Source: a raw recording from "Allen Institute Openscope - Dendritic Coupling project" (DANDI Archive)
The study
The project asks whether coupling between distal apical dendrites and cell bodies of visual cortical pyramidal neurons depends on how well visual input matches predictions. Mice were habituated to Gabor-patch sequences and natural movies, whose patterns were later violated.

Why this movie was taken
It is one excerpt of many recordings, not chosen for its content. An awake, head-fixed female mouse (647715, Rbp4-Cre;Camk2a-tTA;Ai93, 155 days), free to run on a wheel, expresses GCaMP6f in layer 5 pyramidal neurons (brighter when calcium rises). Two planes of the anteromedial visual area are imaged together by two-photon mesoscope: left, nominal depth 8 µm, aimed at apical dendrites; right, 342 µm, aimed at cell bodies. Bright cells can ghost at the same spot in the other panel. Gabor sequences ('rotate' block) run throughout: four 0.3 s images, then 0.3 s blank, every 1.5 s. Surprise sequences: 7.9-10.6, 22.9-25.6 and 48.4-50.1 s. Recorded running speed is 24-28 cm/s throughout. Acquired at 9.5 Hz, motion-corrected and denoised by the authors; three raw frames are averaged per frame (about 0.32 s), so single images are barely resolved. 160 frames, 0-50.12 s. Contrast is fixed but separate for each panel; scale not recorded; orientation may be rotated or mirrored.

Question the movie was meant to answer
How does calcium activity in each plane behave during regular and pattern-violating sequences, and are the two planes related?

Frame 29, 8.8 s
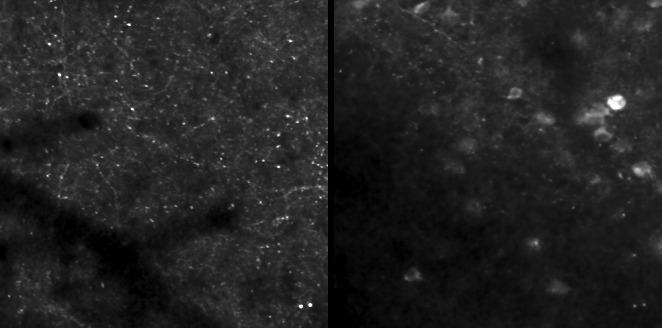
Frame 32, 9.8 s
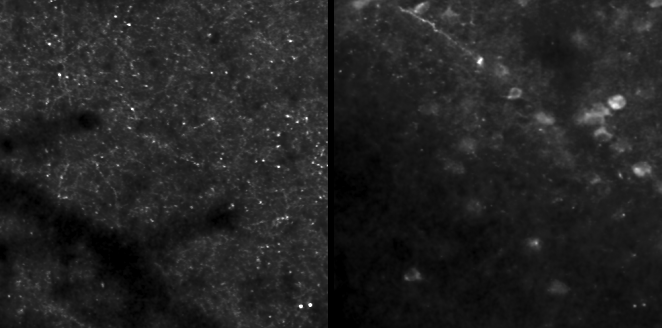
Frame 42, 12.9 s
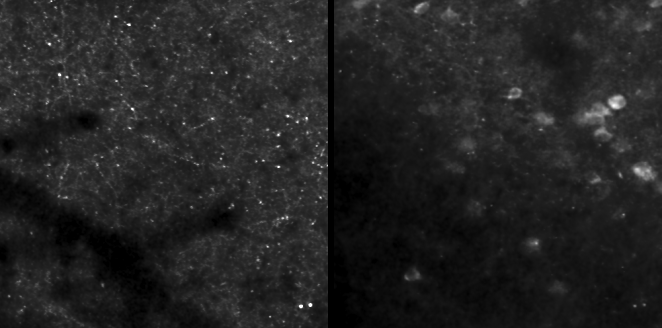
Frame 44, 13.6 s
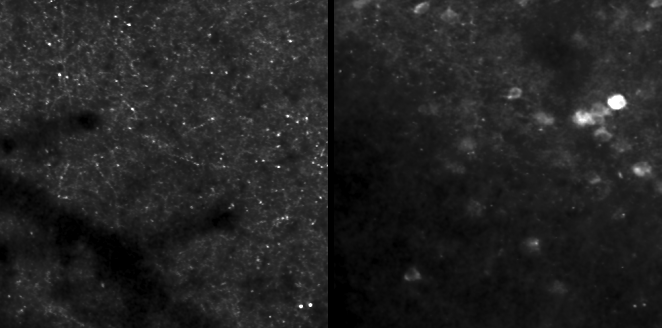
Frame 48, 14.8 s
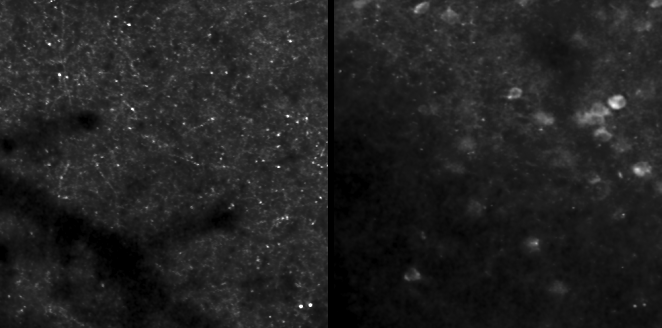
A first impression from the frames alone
A tuft branch and an edge soma are active together twice, both times inside surprise sequences. Seen: both rise at 8.5 s and remain bright at 8.8 s, then fall together by 9.1 s. They rise again at 49.5-49.8 s at non-opposite positions. No joint event was noted in the long regular stretch between. Inference: one neuron's tuft and soma may be coupled, possibly with a preference for the surprise periods. Against that, the first event starts before the probable replaced image (near 8.8 s), only two events exist, and surprise timing was noticed after the fact.

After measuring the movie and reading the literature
Dendrite and cell body flash together twice
A fine dendrite near the brain surface and a blurred object about a third of a millimetre deeper, probably a cell body, brightened within the same 0.3 seconds in two of two events, as expected if they belong to one neuron, but the second time only part of the dendrite lit up and nothing ties the events to the surprising images.

A short, beaded neurite at the right edge of the superficial plane and a blurred, edge-cut object in the deep plane are almost silent for 50 s except twice, and in 2 of 2 events both brighten in the same 0.32 s frame: 8.5-8.8 s and 49.5-49.8 s. In-plane motion, saturation and ghosting do not explain it, although faint opposite-panel signals exist.

The tests that would settle identity, a z-stack trace and the full session, cannot be run here. Those that could be run address chance. With the deep trace as seed, strongly correlated superficial clusters lie only on this neurite. Across 145 time shifts, no repeated distant pair exceeded r=0.76; this one has 0.90. At two stricter thresholds no shift produced any pair sharing all its onsets. Against this, a lower threshold loses the result, correlation falls to 0.37 once both events are removed, and the clip shows more shared onsets across planes than shifts predict, nine pairs against 1.3. Co-active neighbours therefore remain possible. One layer 5 neuron, seen at soma or proximal trunk and at tuft, is inferred at about 0.65. Strong soma-tuft coupling is the known rule in mouse visual cortex (PMC6974354).

The first reader missed that the two events differ. In the first, the neurite lights along its visible length. In the second, the edge blob and a short upper piece return at full strength, but the leftward branch reaches only 6-8%, falling off within about ten pixels. That would fit one daughter branch being entered on one occasion and not on the other. Branch-specific events are known as rare and small, and as failures in particular branches in layer 2/3. Here it is one event in one untraced pair, and similarity of the surrounding structure declines between events (0.79 against 0.95), so focal drift may account for it.

The surprise link does not hold. Two onsets both landing in windows covering 15% of the clip has a 2-3% chance for one structure, with dozens to choose from. The pair is silent in one of three surprise periods, and the onsets straddle the probable replaced image. Clip-wide onsets are not significantly enriched (12/52 and 13/71).

Processing: averaging three raw frames and the authors' denoising set the 0.32 s limit on "together" and could sharpen rises and falls, so lead, lag and decay should not be read. I infer they would not create matching events in separately processed planes. The 50 s excerpt and frame edge do matter: they leave two events, the second at the clip's end, and cut both structures.

None of four other movies contains or convincingly repeats this.

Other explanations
1. Two co-active neurons: about 0.3. For: two events; 9 cross-plane pairs share >=2 onsets against 1.3 expected; left activity is high at frames 28-29 (ranks 150, 149 of 160, a check, partly this neurite). Circular shifts break shared network drive, so they exclude chance, not this. Against: the seeded map finds no other left structure.
2. Artefact (crosstalk, motion, saturation, processing): about 0.05. For: faint opposite-panel signals; frame 159 left similarity rank 4 of 160. Against: non-opposite positions, no saturation, in-plane shifts <=0.1 px, and frames 28 and 158, the onsets, are ordinary in at least one plane.
3. Surprise response: about 0.05. For: 2 of 2 onsets fall in surprise windows. Against: windows cover 15% of frames, giving 2-3% for one structure with about 43 left and 22 right ROIs to choose from; silent in 1 of 3 surprise periods; event 1 precedes the probable replaced image (about 8.8 s), event 2 follows it (about 49.3 s); clip-wide onsets 12/52 (p=0.12) and 13/71 (p=0.41).
4. For the silent branch: slow focal drift. Distal-strip similarity falls from 0.95 (adjacent windows) to 0.79 between events. Not excluded; against it, a sharp edge beside an undimmed blob. Or blob and branch belong to different neurons.

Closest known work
Nearest: PMC6974354 (Francioni 2019, opened, passages read). V1 layer 5 soma, trunk and tuft calcium highly coupled in awake mice, independent of visual stimulation and locomotion; about 40% of somatic events fade towards the tuft; about 3% of tuft events branch-specific, limited to the smallest amplitudes, mostly also seen in the trunk. Same: paired soma-tuft events and a partial tuft event with the soma active. Different: area AM, dense labelling, untraced pair. Left as new: at most one event in which the adjoining piece is at full amplitude while the branch is nearly silent.

PMC8979587 (Landau 2022, opened, passages read): spike-evoked calcium fails in particular branches of layer 2/3 cells while sister branches respond. Same: branch-wise failure. Different: layer 2/3, evoked, and a property of particular branches rather than changing between events.
PMC10860604 (opened, passages read): same kind of stimuli, compartments in different neurons.
PMC13537764 (opened, passages read): frontal layer 5 tufts and somata; mentions global, hemi-tree and local events.
PMC10192216 (not opened): companion dataset.

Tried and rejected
Surprise preference: not supported. Crosstalk, in-plane motion, saturation, repeated frames: insufficient. Brief axial movement: onset frames 28 and 158 mostly ordinary, frame 159 low in the left plane, so not fully excluded. Deep-only event at 45.1 s as decoupling of the same cell: centre differs. Second pair L(218,277)-R(286,223): small spot, clear with two or three of eight somatic peaks; not counted as a second case. Tracing the branch in the earlier session: a curved process lies near the shifted position, identity not established. A check returned nothing and was redone as a check.

